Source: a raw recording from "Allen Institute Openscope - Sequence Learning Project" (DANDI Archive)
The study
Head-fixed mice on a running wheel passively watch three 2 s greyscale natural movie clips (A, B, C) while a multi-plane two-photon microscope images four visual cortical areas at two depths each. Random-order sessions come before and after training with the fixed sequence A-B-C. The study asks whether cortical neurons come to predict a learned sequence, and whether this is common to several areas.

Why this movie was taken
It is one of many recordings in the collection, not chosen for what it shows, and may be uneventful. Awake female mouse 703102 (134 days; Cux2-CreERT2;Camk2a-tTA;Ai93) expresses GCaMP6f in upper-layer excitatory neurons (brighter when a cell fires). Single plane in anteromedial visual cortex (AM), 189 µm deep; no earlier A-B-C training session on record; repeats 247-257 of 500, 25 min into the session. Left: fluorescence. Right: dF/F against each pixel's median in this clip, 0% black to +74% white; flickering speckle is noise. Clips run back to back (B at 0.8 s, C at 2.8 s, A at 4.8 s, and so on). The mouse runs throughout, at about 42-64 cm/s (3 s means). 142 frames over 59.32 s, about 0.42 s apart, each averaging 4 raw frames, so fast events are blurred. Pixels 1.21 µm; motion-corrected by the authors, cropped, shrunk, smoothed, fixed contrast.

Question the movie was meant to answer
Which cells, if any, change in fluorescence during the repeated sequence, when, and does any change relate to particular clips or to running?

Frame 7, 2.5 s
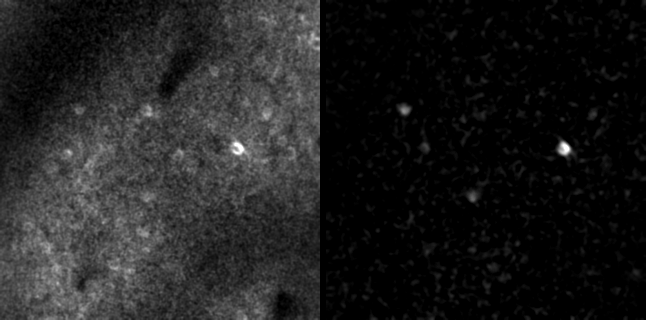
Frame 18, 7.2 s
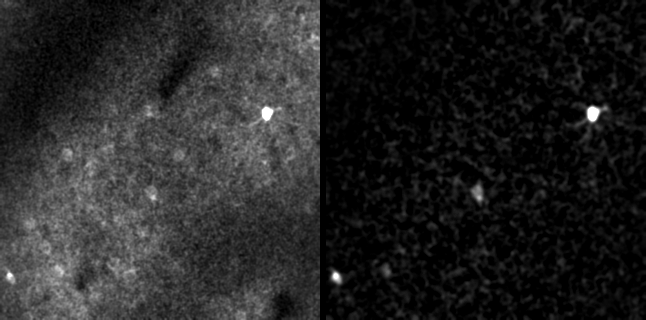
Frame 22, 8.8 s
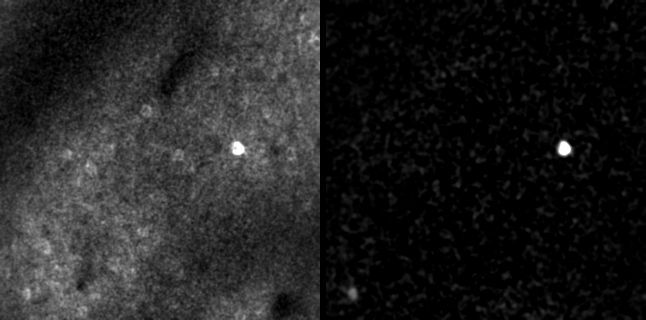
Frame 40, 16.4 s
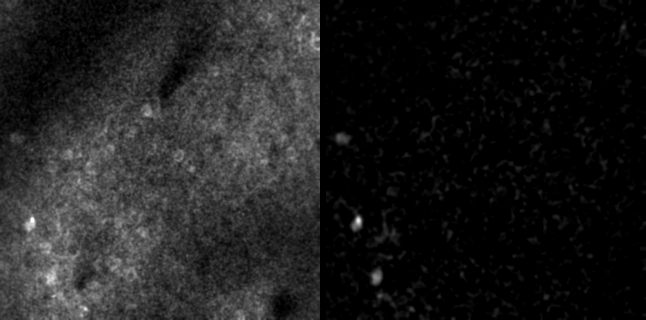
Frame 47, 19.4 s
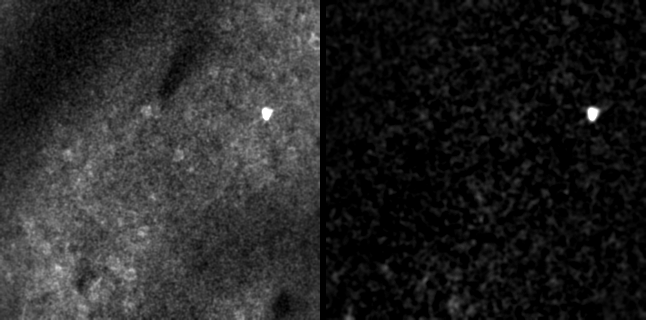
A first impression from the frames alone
The ring-shaped cell's pre-C signal seems to grow or move earlier over the minute. Three cycles are close to 43 samples, so samples 43 frames apart fall at nearly the same sequence phase. In three such series the signal before C increases: 2.5 s bright, then 20.6 and 38.7 s saturated; 8.4 s faint, 26.5 s clear, 44.6 s saturated; 14.3 s faint, 32.4 s modest, 50.5 s bright. At a still earlier phase the cell is silent at 20.2 and 38.3 s but rising by 56.4 s. Inference: response gain may rise, or onset may advance, as prediction of C would allow. The main rival is a small phase slip between samples and cycles (a few hundredths of a second per step), which would mimic growth on a steep rising edge.

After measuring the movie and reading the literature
Apparent growing signal is mostly a timing slip
A neuron that seemed to respond earlier and more strongly as a movie sequence repeated was mostly being sampled slightly later in the sequence each time, and in a random-order session what appears to be the same cell fires at the end of clip B whatever comes next.

Two tests that would settle this could not be run: unaveraged frames with recorded stimulus times across all 500 repeats, and a random session before training. What follows concerns one cell and ten cycles.

The cell is a ring-shaped AM neuron that bursts once per A-B-C cycle, rising about 0.4 s before clip C in 10 of 10 cycles. The first reader saw that samples 43 frames apart brighten through the minute and proposed growth or earlier onset, as prediction of C would allow.

The samples are as described: four of four series climb. But session counts give a clip length of 2.0016 s, so 43 frames outlast three cycles by 0.076 s. Each series steps up the burst's steep rising edge. The excerpt's averaging to 0.42 s frames, with this phase slip, is enough to produce the appearance. At true phase the ten pre-C samples follow phase (Spearman 0.98), not cycle number (0.08). With phase included, the remaining advance is 3-5 ms per cycle, not significant, against 25 ms of slip. Burst size is flat. Falling-edge series end dimmer in 6 of 6, though three are not strictly monotone, and other locked cells brighten or dim by flank.

Several measurements lean the other way. All main-movie regression estimates are positive; a halo template fit gives 5 ms per cycle at p=0.01, not seen in the soma; predictions from other cycles missed the size of two series on the low side and one on the high side; and the neighbours' own period fit was 2.0026 s. A small advance, up to about 13 ms per cycle, is therefore not excluded.

Does the burst predict C? The same field was found in two more sessions, and registration lands on a cell with the same behaviour; identity is inferred. In random order it bursts at the end of 7 of 7 B clips, before A, B or C alike, and at none of 23 other clips, ten of which led into C. So it depends on B, not on C coming next. That late-B image content drives it is untested. No significant advance or growth appeared in any of the three sessions. The mouse is still in both later clips, so running is not required.

No paper for this dandiset was found, and the record holds no such result. Time-locked movie episodes with unstable gain are known in mouse V1 (PMC8397750), and movie-locked firing in AM-PM (PMC10619982). Nothing new is left.

Verdict: the growth is mainly a sampling artefact on an ordinary stimulus-locked response.

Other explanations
1. Onset advances over the minute: about 3%. For: positive n.s. cycle terms and the halo template fit. Against: soma p=0.49, upper limit about half the slip, no advance in two other movies.
2. Gain rises over the minute: about 1%. Against: burst mean p=0.67, halo peak p=0.80.
3. Learned anticipation of C, not growing: about 3%. Against: 4 of 7 bursts precede A or B, and 0 of 10 non-B clips followed by C carry one. Random session is post-training only.
4. Running, bleaching or focus: about 1%. The burst persists in two sessions with the mouse still; background flat.

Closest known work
Nearest: PMC8397750 (passages opened): mouse V1 neurons give movie episodes precise in time but unstable in gain across weeks. Same: time-locked burst over two weeks with changing size. Differs: V1, GCaMP6s, no A-B-C training.
PMC10849505 (passages opened): V1 sequence learning; ramping before the next sequence was present at baseline and early trials and unchanged by training; temporal pattern did not change significantly over a session. Differs: grey gaps between sequences, V1.
PMC10619982 (passages opened): movie-fields in 97% of LGN, V1 and AM-PM neurons. Same: movie-locked firing including AM-PM. Differs: a continuous Allen Brain Observatory movie, no A-B-C training.
Left as new: nothing beyond one more example.

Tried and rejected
Free clip length 2.000-2.005 s: conclusion depends on it, so it was pinned from session counts. Per-cell period fits: too loose as a clock (ring cell 2.0006, neighbour 2.0020, joint others 2.0026). Template fits: soma -2.2±3.1 ms/cycle p=0.49, halo -5.1±1.6 p=0.01; even at face value about 46 ms in a minute against 152 ms of slip per three-sample series. Other mice had no periodic cells by the same criterion. Corrected on re-check: 10, not 11, non-B clips were followed by C; 3, not 2, falling series are non-monotone. Half-rise across days (-0.41, -0.36, -0.32 s) is not used as evidence of delay: about ±0.05 s clock error, saturation and running differ.

